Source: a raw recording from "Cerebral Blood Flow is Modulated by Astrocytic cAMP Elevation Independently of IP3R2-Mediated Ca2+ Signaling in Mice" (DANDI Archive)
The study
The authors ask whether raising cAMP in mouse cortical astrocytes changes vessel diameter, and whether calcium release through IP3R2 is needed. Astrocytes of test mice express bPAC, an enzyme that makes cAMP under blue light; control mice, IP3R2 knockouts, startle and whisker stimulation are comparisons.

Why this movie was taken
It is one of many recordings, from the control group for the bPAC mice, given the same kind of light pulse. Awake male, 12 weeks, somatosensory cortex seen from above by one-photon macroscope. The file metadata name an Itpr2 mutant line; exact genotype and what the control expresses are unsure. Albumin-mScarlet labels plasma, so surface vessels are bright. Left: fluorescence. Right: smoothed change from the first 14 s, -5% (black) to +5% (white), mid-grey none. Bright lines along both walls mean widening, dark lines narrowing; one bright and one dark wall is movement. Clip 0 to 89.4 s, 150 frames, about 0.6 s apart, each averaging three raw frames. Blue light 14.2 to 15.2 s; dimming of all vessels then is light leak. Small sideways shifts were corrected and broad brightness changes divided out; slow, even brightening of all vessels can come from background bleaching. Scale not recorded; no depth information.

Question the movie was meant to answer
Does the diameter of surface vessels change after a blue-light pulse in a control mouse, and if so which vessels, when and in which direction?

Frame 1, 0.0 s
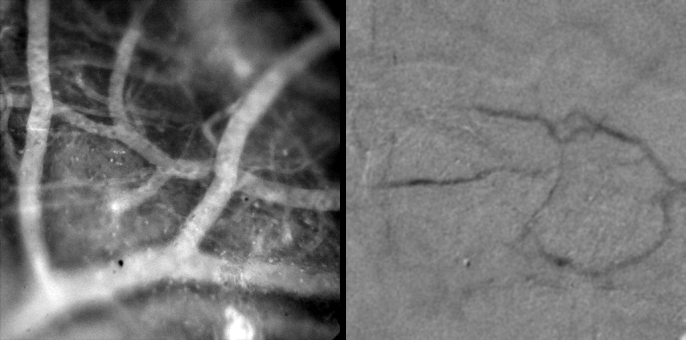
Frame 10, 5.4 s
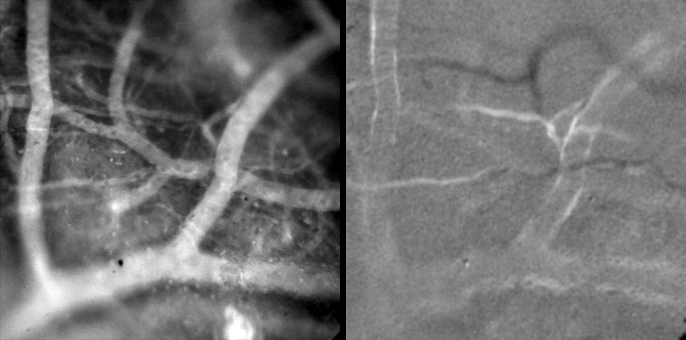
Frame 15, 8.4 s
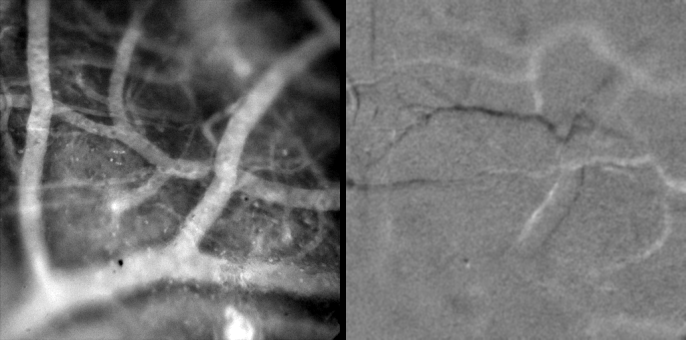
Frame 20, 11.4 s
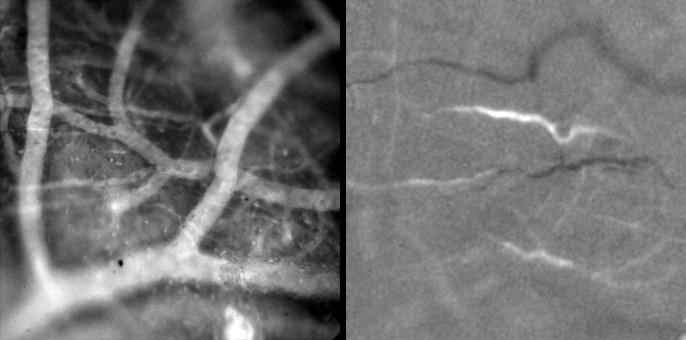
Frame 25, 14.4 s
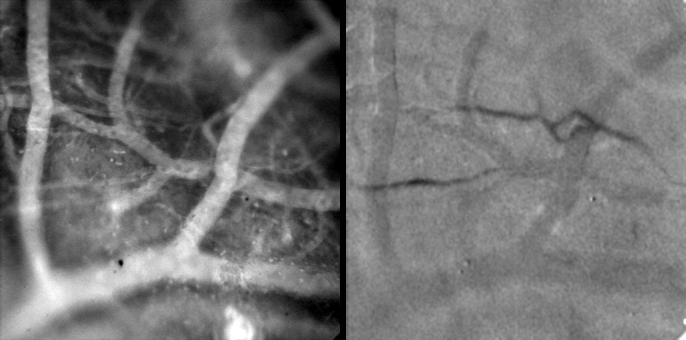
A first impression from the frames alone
Travelling plasma-rich and plasma-poor stretches at about 0.3-0.55 Hz, either real haematocrit packets or a strobed heartbeat pattern. Seen: lumen-filling bright and dark stretches occupy part of a branch and then lie farther along. The onward branch follows the crossing branch by about 0.6 s, before and after light, and the order within passes is always the same. Known: plasma label is excluded by red cells, and mouse breathing and heartbeat are normally faster than this. Inference: red-cell content entering pial arterioles fluctuates slowly in an awake mouse, which would bias any plasma-intensity measure of diameter. A serious rival is strobing. Three averaged raw frames per 0.6 s imply raw sampling near 5 Hz. With short exposures a heartbeat slightly above 10 Hz would alias to about 0.4 Hz, survive the averaging, and turn true delays of tens of milliseconds into apparent delays near half a second. That would also fit the expected fast arteriolar flow. Either outcome matters for how such recordings are read.

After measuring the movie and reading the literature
Drifting plasma-rich stretches in thin brain-surface vessels
In one awake mouse, thin vessels at the brain surface repeatedly brighten and dim, mostly without measurable widening, and the change drifts along them over up to about 0.7 seconds in a constant direction; it is probably slow variation in the red-cell content of the blood, though the cause is untested.

What could not be tested comes first: red cells were not labelled, and unaveraged frames, exposure time, scale, heartbeat and breathing were unavailable. One supporting test was mixed. Width stayed fixed between bright and dim frames at 10 of 12 hand-placed positions but at only 7 of 13 automatic ones, and at 16 of 29 in other movies.

What is seen: thin vessels brighten and dim by 0.6-1.3%, against about 0.15% in background and large-vein mean traces, and the change moves along them. Direction is the same in 10 of 10 chosen pairs, in all four time windows, before and after light; delays barely move when any 30 frames are dropped. The pairs share vessels in one movie. At the 10 hand-placed positions, height above background changes 1.25- to 2.3-fold at fixed width. I infer varying plasma-to-red-cell ratio.

Could sampling produce this? The record gives 5 Hz, and three frames are averaged, so a heartbeat near 10 Hz could be strobed. Of 422 matched strobe simulations, 0 equalled the upper-to-far-onward pair and 0 the upper-to-loop-end pair, against 108 and 267 of 300 slow-transport simulations; short-delay pairs discriminate less, up to 34 of 422. Against my reading, only 2 of 10 pairs meet my first strict criterion, one loop pair has flat phase from 0.17 to 0.40 Hz, pixelwise fits barely differ (0.932 vs 0.914), and 3 of 7 automatic segments clearly favour delay. Strobing is less likely, not excluded. Averaging itself preserved known slow delays in simulation. Background division cannot delay one vessel against another.

Arteriole is not established. Three branches lead and a shared right-edge outlet lags, suggesting converging, venous flow, but a second branch adds little (R2 0.73 to 0.78) and calibre grows downstream in only one branch of two measured. The rhythm is a broad band, and other fields lead at 0.10-0.32 Hz.

One vessel pair is mirror-image (r -0.84; -0.75 after background removal), as if red cells were shared alternately at an upstream fork. That fork is unseen.

Elsewhere, 4 of 5 movies have delayed segments, 11 of 12 with constant direction, but only 7 of 12 favour delay; support is clear in two controls.

Nearest opened work is PMC6750893, alternating red-cell sharing at capillary forks. New here is following slow brightness swings along connected surface vessels. The source paper could not be opened. Practically, lumen brightness in these recordings should not be read as diameter.

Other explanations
1. Strobed heartbeat (record: 5.0 Hz). Test: 422 simulated, three-frame-averaged strobed heartbeats matched to the recorded autocorrelation, and 300 slow-transport simulations per pair as positive control. A result as good as the data arose in: upper to far onward branch 0 of 422 strobe vs 108 of 300 slow; upper to loop end 0 vs 267; upper to loop start 7 vs 277; upper to onward start 3 vs 149; along lower branch 4 vs 266; low branch to loop 1 vs 17 (poor under both); short delays discriminate less, low branch 34 vs 231 and lower to onward 25 vs 277. Against my reading: only 2 of 10 pairs meet the strict criterion I first quoted, and for 4 short-delay pairs slow transport itself almost never meets it; a steady, harmonic-rich heartbeat can partly imitate a delay. A heart rate staying on one side of 10 Hz would also keep direction. About 15%.
2. Slow dilation waves in vessels 6-9 px wide. For: width unchanged in only 7 of 13 automatic positions here and 16 of 29 elsewhere, wider when bright at 7 of 29. Against: 10 of 12 hand-placed positions with up to 2.3-fold change. About 12%.
3. Focus or movement. Against: ordered delays, large veins not sharing the signal (r -0.14). Movement exists as vein-wall lines. About 3%.
4. Aliased breathing. Averaging three frames would cut 2 Hz to about a fifth (calculation). Not simulated. About 5%.
5. Background division. Could not delay one vessel against another; the mirror-image vessel survives removal of background (r -0.75), but undivided data were not available.

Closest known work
Nearest opened: PMC6750893 (passages): alternating red-cell distribution at diverging capillary bifurcations gives negatively correlated outflow velocities, and red-cell distribution fluctuates. Same: fluctuating, alternating red-cell sharing. Differs: capillaries, velocity, largely simulation.
PMC10487464 (passages): same label, thinned skull, awake mice, 16.6 or 5.2 Hz; diameter only.
PMC9606131 (passages) and PMC12698288 (passages): plasma labels and wide-field imaging; no travelling fluctuations in passages read.
PMC9191662 (passages): kilohertz imaging, pulsation at heart harmonics, disturbed flow at converging venules, plasma-only capillary branch; not slow packets.
PMC4181491 (opened in full): dural vessels mostly constrict in locomotion; diameter only.
PMC11931294 (passages): haemoglobin falls in draining and meningeal veins at locomotion; no travelling packets in passages read.
Left as new: slow plasma-brightness swings followed along connected surface vessels with a measured delay, and one mirror-image vessel pair, by ordinary macroscope.

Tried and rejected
Strict strobe criterion of a check: met by only 2 of 10 pairs and impossible for short delays, so replaced by per-pair comparison with a positive control. First strobe simulation did not discriminate cleanly. PC loop plot: uninformative, PC2 is vein movement. Sharp single frequency: weak. Short connecting vessel F: incoherent, no delay claimed. One automatic segment with delay -1.46 s (R 0.50, constant phase 0.94) crosses from the inverted vessel and is not used as a delay. Parts of the lower-right path gave no usable fit, R 0.56-0.60. Seed maps in other movies too patchy for topology. All ten literature searches used.

